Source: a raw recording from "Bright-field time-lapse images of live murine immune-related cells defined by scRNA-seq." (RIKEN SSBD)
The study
Single live mouse cells were filmed in bright field, then isolated by an automated cell picker and profiled by single-cell RNA sequencing, which gave each cell its type. One set covers three cell lines (T cell, leukemia, hematopoietic progenitor); the other covers primary peripheral blood mononuclear cells (CD4+ T, CD8+ T and B cells).

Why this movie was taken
It is one of many recordings made to pair a label-free movie of a cell with its sequencing-defined type. This cell was typed as a primary blood B cell. No treatment, stimulus or control is recorded; medium, temperature and substrate are unknown. Imaging: Nikon Ti2-E inverted microscope, 20x objective, transmitted light, one focal plane, greyscale, no reporter; brightness is optical contrast and depends on focus. There are 30 frames, 1 min apart, 0 to 29 min. The single panel is a 32 x 32 µm crop, enlarged 4x (bicubic) from 100 x 100 px to 0.08 µm per pixel, with one fixed contrast and no frames dropped or averaged. The crop appears to be re-centred on the cell in each frame (inferred), so travel cannot be read. Any other cell in view is of unknown type. It was not chosen for any event and may be uneventful.

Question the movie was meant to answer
What do the outline, size, surface and internal texture of this cell look like over 29 min, and do they change?

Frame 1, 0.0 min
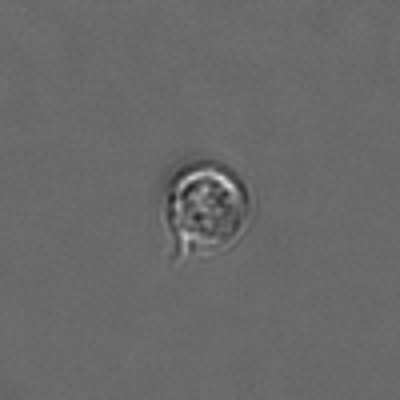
This small blood B cell is in a mostly rounded state, about 6 to 6.5 µm across, with one narrow process extending roughly 2 µm from its edge. That size fits a resting lymphocyte rather than an enlarged, activated blast, although sequencing, not shape, identified it as a B cell.

In such cells a nucleus with condensed chromatin fills most of the volume, leaving a thin rim of cytoplasm with few mitochondria. The coarse mottling inside the cell is therefore probably mostly chromatin, perhaps with some organelles overlying it; without a label the two cannot be separated. Beneath the membrane, an actomyosin cortex keeps a lymphocyte round, while local actin polymerisation pushes out microvilli, ruffles or a leading edge, and contraction behind can draw out a tail-like uropod.

The process could be a small actin-based protrusion, a uropod or a retraction fibre stuck to the substrate; one frame cannot decide, and attached debris is also possible. The smooth outline elsewhere shows no blebbing or shrinkage that would suggest dying.

No stimulus is recorded, so the movie probes baseline behaviour: whether the cortex holds this shape, whether the process persists, moves or retracts, and whether the interior rearranges over 29 min.

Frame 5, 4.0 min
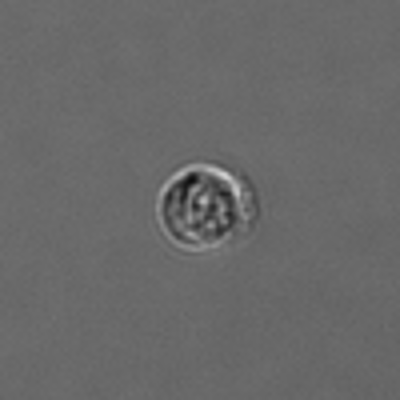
The B cell's outline changes from minute to minute, either because its surface is being remodelled or because it is turning. The narrow process is gone by 1 min, leaving a broad, pale fringe on the same side. The cell is nearly round at 2 min, then at 3 min carries an uneven cap on roughly the opposite side, with a small tip. By 4 min the cap lies farther around the edge as a crescent about 1.5 µm wide, beside a smooth body.

Such speed fits actin polymerising into thin ruffles while the cortex contracts elsewhere, probably without a stable front and rear. This makes a persistent uropod less likely, although a retraction fibre could have let go. The alternative is a loosely held cell rolling, carrying one cap around. The rim also reverses between 2 and 4 min, from mostly dark-edged to mostly bright-edged, so the cell's height or the focus shifted just as the cap came into view; some of the change may be a different level of the same cell. The internal mottling changes every minute too, so chromatin or organelle movement cannot be inferred. The body remains about 6.5 µm across, with no sign of sustained swelling or shrinkage.

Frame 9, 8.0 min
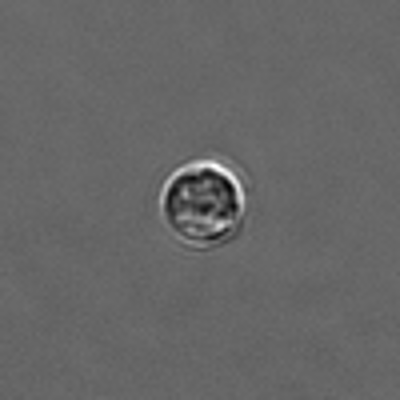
The B cell has pulled in or hidden its surface cap and returned to a nearly smooth sphere. The crescent is largely lost by 5 min, when a small notch interrupts that side, but a very faint fringe still lies just outside the same flank at 6 min, so the cap fades rather than vanishing at once. A tiny bump appears at another point on the edge at 6 min, and by 8 min the outline is nearly round and still about 6.5 µm across. Ruffles withdraw this fast when their actin depolymerises and cortical tension draws the membrane back.

Rolling remains a strong rival, as does a cap slipping out of focus above or below the body. At 5 min a curved boundary inside the cell sets a rounded mass off from a crescent, perhaps the nucleus and off-centre cytoplasm, or the cap now lying over or under the body. The boundary is unclear at 6 and 7 min, and a differently oriented band crosses the cell at 8 min, as reorientation could produce, though focus also shifts the rim and texture. No lasting polarity, spreading or blebbing has appeared.

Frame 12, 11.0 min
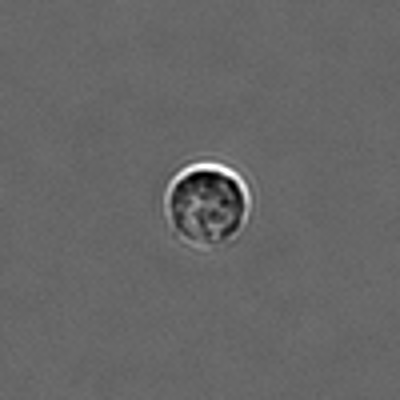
The B cell is in a quieter rounded phase, holding a nearly circular outline about 6.5 µm across for at least four consecutive frames, with only a slight, faint fringe outside the rim at 8 and 9 min. The early caps and process have so far not led to crawling or spreading. An intact cortex under even tension would hold this shape, and a steady diameter argues against net swelling or shrinkage. The rim is also brighter than in the earlier frames, so the cell sits at a different focal level; a small cap above or below the body could go unseen, and roundness alone does not prove the surface is still. The brighter rim stays on one side while the interior changes, so it is probably optical shading rather than a polarised cap.

The interior still changes every minute: the band is replaced at 9 min by a curved boundary around a rounded mass, then by scattered patches, and at 11 min by a line reaching the edge beside a slight break in the rim. That break could be a shallow membrane fold or a small ruffle seen edge-on. No feature can be followed between frames, so rolling, focus shifts and real movement of nucleus or organelles remain unseparated.

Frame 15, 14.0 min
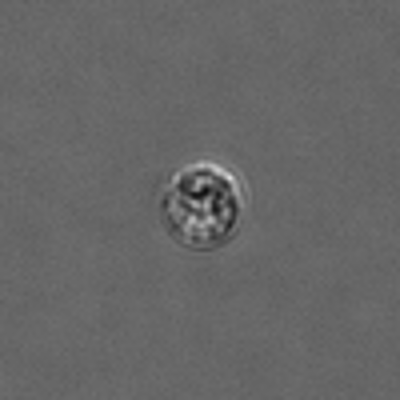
The B cell's quiet rounded phase ends as its outline deforms again. It stays nearly round at 12 min, with the slight break in its rim still present. By 13 min a faint knob about 1.5 µm long projects from another side, and by 14 min that is gone and a broad, shallow cap sits at one end, set off by a small step in the outline and a curved boundary running into the cell.

A knob that comes and goes within a minute fits a short actin-based protrusion or a small bleb, where membrane briefly lifts from the cortex; passing debris is also possible. The cap could be a new ruffle or a local cortical constriction. Equally, one lasting appendage may be carried in and out of view as the cell rolls, which would also explain the reshuffled interior. The weaker rim at 14 min suggests a change in height or focus too. The main body shows no clear swelling or shrinkage.

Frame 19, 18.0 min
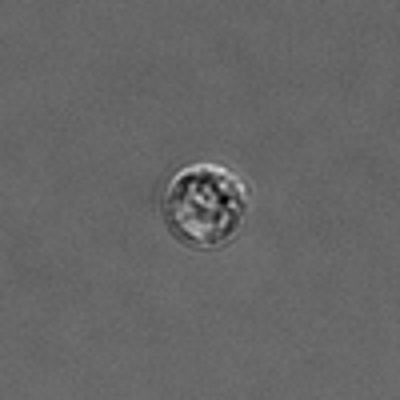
The B cell draws or turns its end cap back into a rounded outline by 15 min, then deforms again on a small scale, so its outline stays changeable without committing to a front and rear. At 15 min a curved boundary lies about 1 µm inside part of the edge, crossed by a short radial streak. This could be the nucleus within a thin cytoplasmic rim, with a membrane fold across it, or the cap or process now lying over or under the cell.

One flank is granular from 15 min, bears a pointed tip under 1 µm long at 17 min, and has only a low shoulder nearby at 18 min. The tip stands at almost the same point on the edge as the knob of 13 min, so one site has now deformed at least twice within four minutes. Local actin polymerising and then withdrawing would fit. This recurrence hints at a locally active patch and slightly weakens continuous free rolling, but an appendage rocking in and out of view remains possible. The diameter still shows no clear trend, and no sustained blebbing appears.

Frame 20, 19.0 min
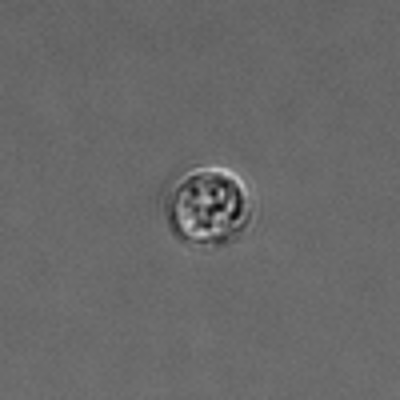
The B cell smooths the flank that had been irregular since 15 min. The low shoulder is gone at 19 min, and in its place a thin crescent, about 1 µm wide, hugs that side, set off from the rounded main body by a sharp curved boundary and ending in a small step in the outline. A ruffle folding back against the body would look like this, as would cytoplasm pooled beside an off-centre nucleus. The crescent lies on the same flank as the recent tip and shoulder, which modestly supports a locally active patch, but a lasting appendage swinging over the body by rolling fits as well.

The interior now shows a few separate dark spots, which could be chromatin clumps or organelles; none can be matched to the previous minute. The cell looks slightly smaller, nearer 6 µm, but the rim fringes changed too, so a focus shift is more likely than real volume loss.

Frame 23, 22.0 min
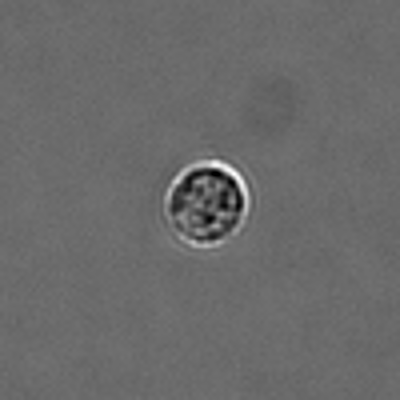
The B cell's outline bulges on a new side and then rounds up again within about two minutes. By 20 min the crescent of 19 min is no longer distinct, and the roughly opposite flank bulges into a blunt shoulder crossed by sharp streaks, as folded membrane would look; the body is longer by about a fifth along that axis than across it. Only a knob of about 1 µm remains there at 21 min, and by 22 min the outline is smooth. A ruffle collapsing to a small remnant before withdrawal would fit, as would an appendage rolling out of view. The switch of side weakens my idea of a locally active patch.

At 22 min the rim brightens nearly all round and the interior darkens, which points to a focus or height change. The apparent diameter, again about 6.5 µm, therefore does not show growth, and the altered interior does not show chromatin movement.

A faint, out-of-focus object, perhaps another cell or debris, enters view at 20 min about 15 µm away, centre to centre, and lies about 10 µm away by 22 min. It makes no visible contact and probably sits at another level, so nothing links it to the bulge or the rounding.

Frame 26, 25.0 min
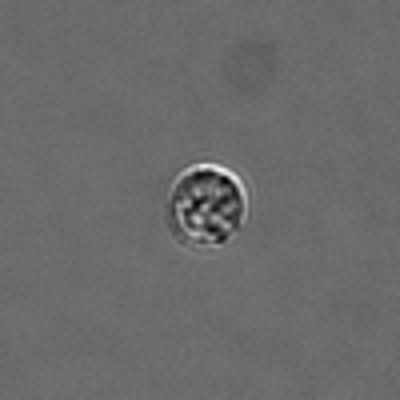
The B cell's outline is drawn into a short tail at one point, and the tail is gone again within a minute. At 23 min the body tapers into a pointed tip about 1.5 µm long, at 24 min the outline is nearly round, and by 25 min a crescent about 1 µm wide lies beside the area where the tip had been, behind a sharp curved boundary.

The taper shows the cell's own outline being drawn toward the tip, which makes loosely attached debris less likely. Local actin-driven extension, cortical contraction into a brief uropod-like tail, or a tether tugging on the membrane could each do this. The crescent may be the process folded against the body, or cytoplasm beside an off-centre nucleus.

A pointed process resembling that at 0 min also fits one lasting appendage turning in and out of view, so these may not be separate protrusions. The interior again cannot be tracked, and the neighbouring faint object stays about 11 to 13 µm away, centre to centre, without visible contact.

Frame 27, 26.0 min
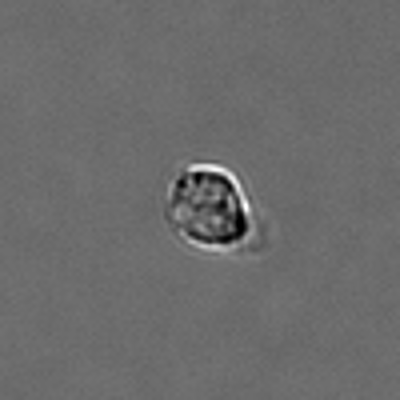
The B cell breaks its round symmetry again, its main body drawn into a blunt corner within one minute. One flank flattens into an almost straight edge running to that corner, and a very faint fringe reaches about 1.5 µm beyond it. The crescent of 25 min is no longer distinct, and the new corner lies roughly a quarter-turn around the cell from it.

A straight flank suggests the cortex is being pulled or contracting unevenly, and the pale fringe could be a thin actin-driven ruffle or sheet, much fainter than the body because it holds little material. A lasting appendage swung into profile by rolling fits too: a tapered cell seen end-on would look as round as it did at 25 min. The fringe could also be loose material beside the cell; the faint neighbouring object is no longer visible where it was.

The body is now clearly elongated toward the corner, about 7.5 by 6 µm between its rims, the most drawn-out shape so far. This is a change of profile, not evidence of volume gain, because depth is unseen. The altered rim and interior texture again cannot separate internal movement from reorientation or focus.

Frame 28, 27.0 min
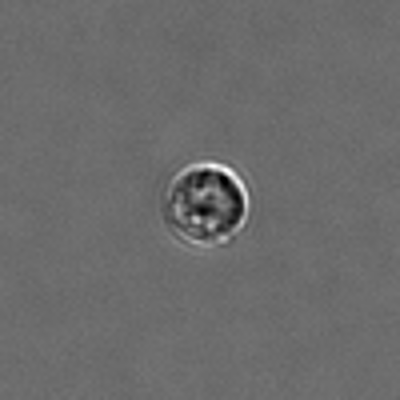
The B cell is nearly spherical again within one minute of its most drawn-out shape. The blunt corner and straight edge of 26 min are gone, and so is the faint fringe beyond them. Corner and fringe disappearing together makes the fringe more likely part of the cell, or something tethered to it, than loose material nearby, though this does not prove it.

A thin ruffle whose actin depolymerises, or a tether letting go, would allow even cortical tension to round the cell this fast; a tapered cell turning end-on would look the same, and tension itself is not visible here. A bright bead well under 1 µm remains on the rim close to the former corner. It could be the collapsed remnant of the fringe, like the knob left at 21 min, or the tip of a lasting appendage now turned mostly out of view.

The body is again about 6 to 6.5 µm across, with no clear volume change. Two bright spots and a dark patch now mark the interior, but none can be matched to the previous minute.

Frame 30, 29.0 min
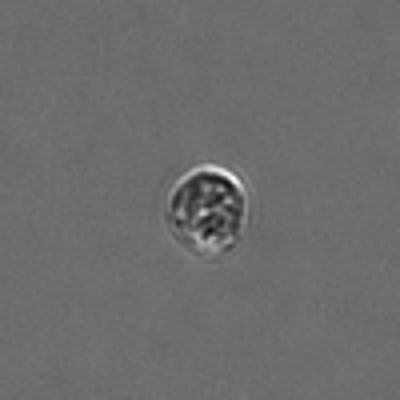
The B cell shows a process again at the site of the rim bead, then ends the movie slightly elongated. At 28 min a knobbly process reaches roughly 1.5 µm beyond the rim there. By 29 min it is no longer separate; the body is egg-shaped, about 7.5 by 6.3 µm, with a pale, granular blunt end on nearly the same side. The bead of 27 min may therefore have been the base or tip of a continuing process rather than a spent remnant. The rim also loses much of its brightness between 27 and 28 min, so a shift in height or focus may have brought the process into view.

Actin-driven membrane folding into a ruffle, followed by cytoplasm filling a broader lobe, could produce this; so could a lasting appendage rolling into profile and then overlapping the body. The elongation is milder than at 26 min, when the cell rounded up a minute later, so it need not mark a lasting new state, and it does not show volume gain because cell depth is unseen.

Over 29 min, the cell alternates between round and one-sided shapes without holding a stable front and rear, sustained spreading or blebbing. Its interior never becomes trackable, so cortical activity and rolling remain unresolved.

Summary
A small blood B cell keeps its shape through a balance known from other lymphocytes: an actomyosin cortex under tension rounds the cell, while local actin polymerisation folds or pushes the membrane outward. In T cells, for example, lowering the actin nucleator Arp2/3 reduces cortical tension and replaces lamellipodia with blebs (PMC7028084). This cell repeatedly left and regained a round outline about 6 to 6.5 µm across. It began with a narrow 2 µm process (0 min), lost it by 1 min, and carried a one-sided cap at 3 to 4 min that faded by about 6 min. It was then nearly round from 8 to 12 min, the longest quiet phase. A knob (13 min), cap (14 min), small tip (17 min), crescent (19 min) and shoulder (20 min) followed. It rounded at 22 min, tapered to a tip at 23 min, formed a corner at 26 min, rounded at 27 min, and showed a process at 28 min before ending egg-shaped. No stable front and rear formed. Ruffling with cortical contraction could explain this, but a loosely attached cell rolling with one lasting appendage would look much the same, and the cell's height or the focus shifted during the movie.

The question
The movie answers this partly. The outline clearly changes, between nearly circular (11 and 27 min) and one-sided (0, 4, 20, 23, 26 and 29 min). Size shows no sustained trend; the elongated profiles, most drawn out at 26 min (about 7.5 by 6 µm) and milder at 29 min, are shape changes and cannot establish volume gain, because depth is unseen. The surface is mostly smooth, with brief processes, caps and crescents (19 and 25 min) and no sustained blebbing. The internal texture is coarse and looks different every minute. Matching it between successive minutes, allowing for a turn within the image plane, rarely did better than chance, so the movie does not show whether chromatin or organelles moved, the cell tumbled, or focus shifted. Another B cell of the same dataset kept a smooth round outline for 29 min while its interior also looked different in most minutes, so a changing interior need not mean an active surface. The cause of the outline changes stays open.

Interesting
1. Deformations often last only a minute or two, but they do not fall at random around the edge: the knob at 13 min and tip at 17 min share one spot, the crescent at 19 min lies on the same flank, and the bulge at 20 min then appears on roughly the opposite side. This could mean a patch of cortex active for several minutes, or one appendage rocking and then turning over. Confidence is high for the shape changes and low for the cause. Filming every few seconds in 3D with labelled F-actin and a surface-bound bead would separate them; blocking actin polymerisation should stop ruffling but not passive rolling.

2. The longest round phase (8 to 12 min) has a bright rim, while the reversal of the rim (2 to 4 min) and its dimming (14 and 28 min) accompany caps and processes; the tip at 23 min and corner at 26 min, with bright rims, are exceptions. The cell may change height as it changes shape, or focus may decide which appendages are visible. Confidence is moderate for the association and low for its meaning. Z-stacks at each minute would decide.

3. A sharp curved boundary sometimes sets a rounded mass off from a crescent about 1 µm wide (5, 19 and 25 min). It could be an off-centre nucleus beside cytoplasm, or a folded process. Confidence is low. Live DNA and membrane dyes with confocal sections would decide.

4. A rim bead (27 min) precedes a process (28 min) and a blunt end (29 min) on nearly the same side, hinting at a persistent protrusion site or appendage. Confidence is low to moderate, from one sequence. Longer, faster membrane-labelled movies of many B cells would show whether such sites recur.

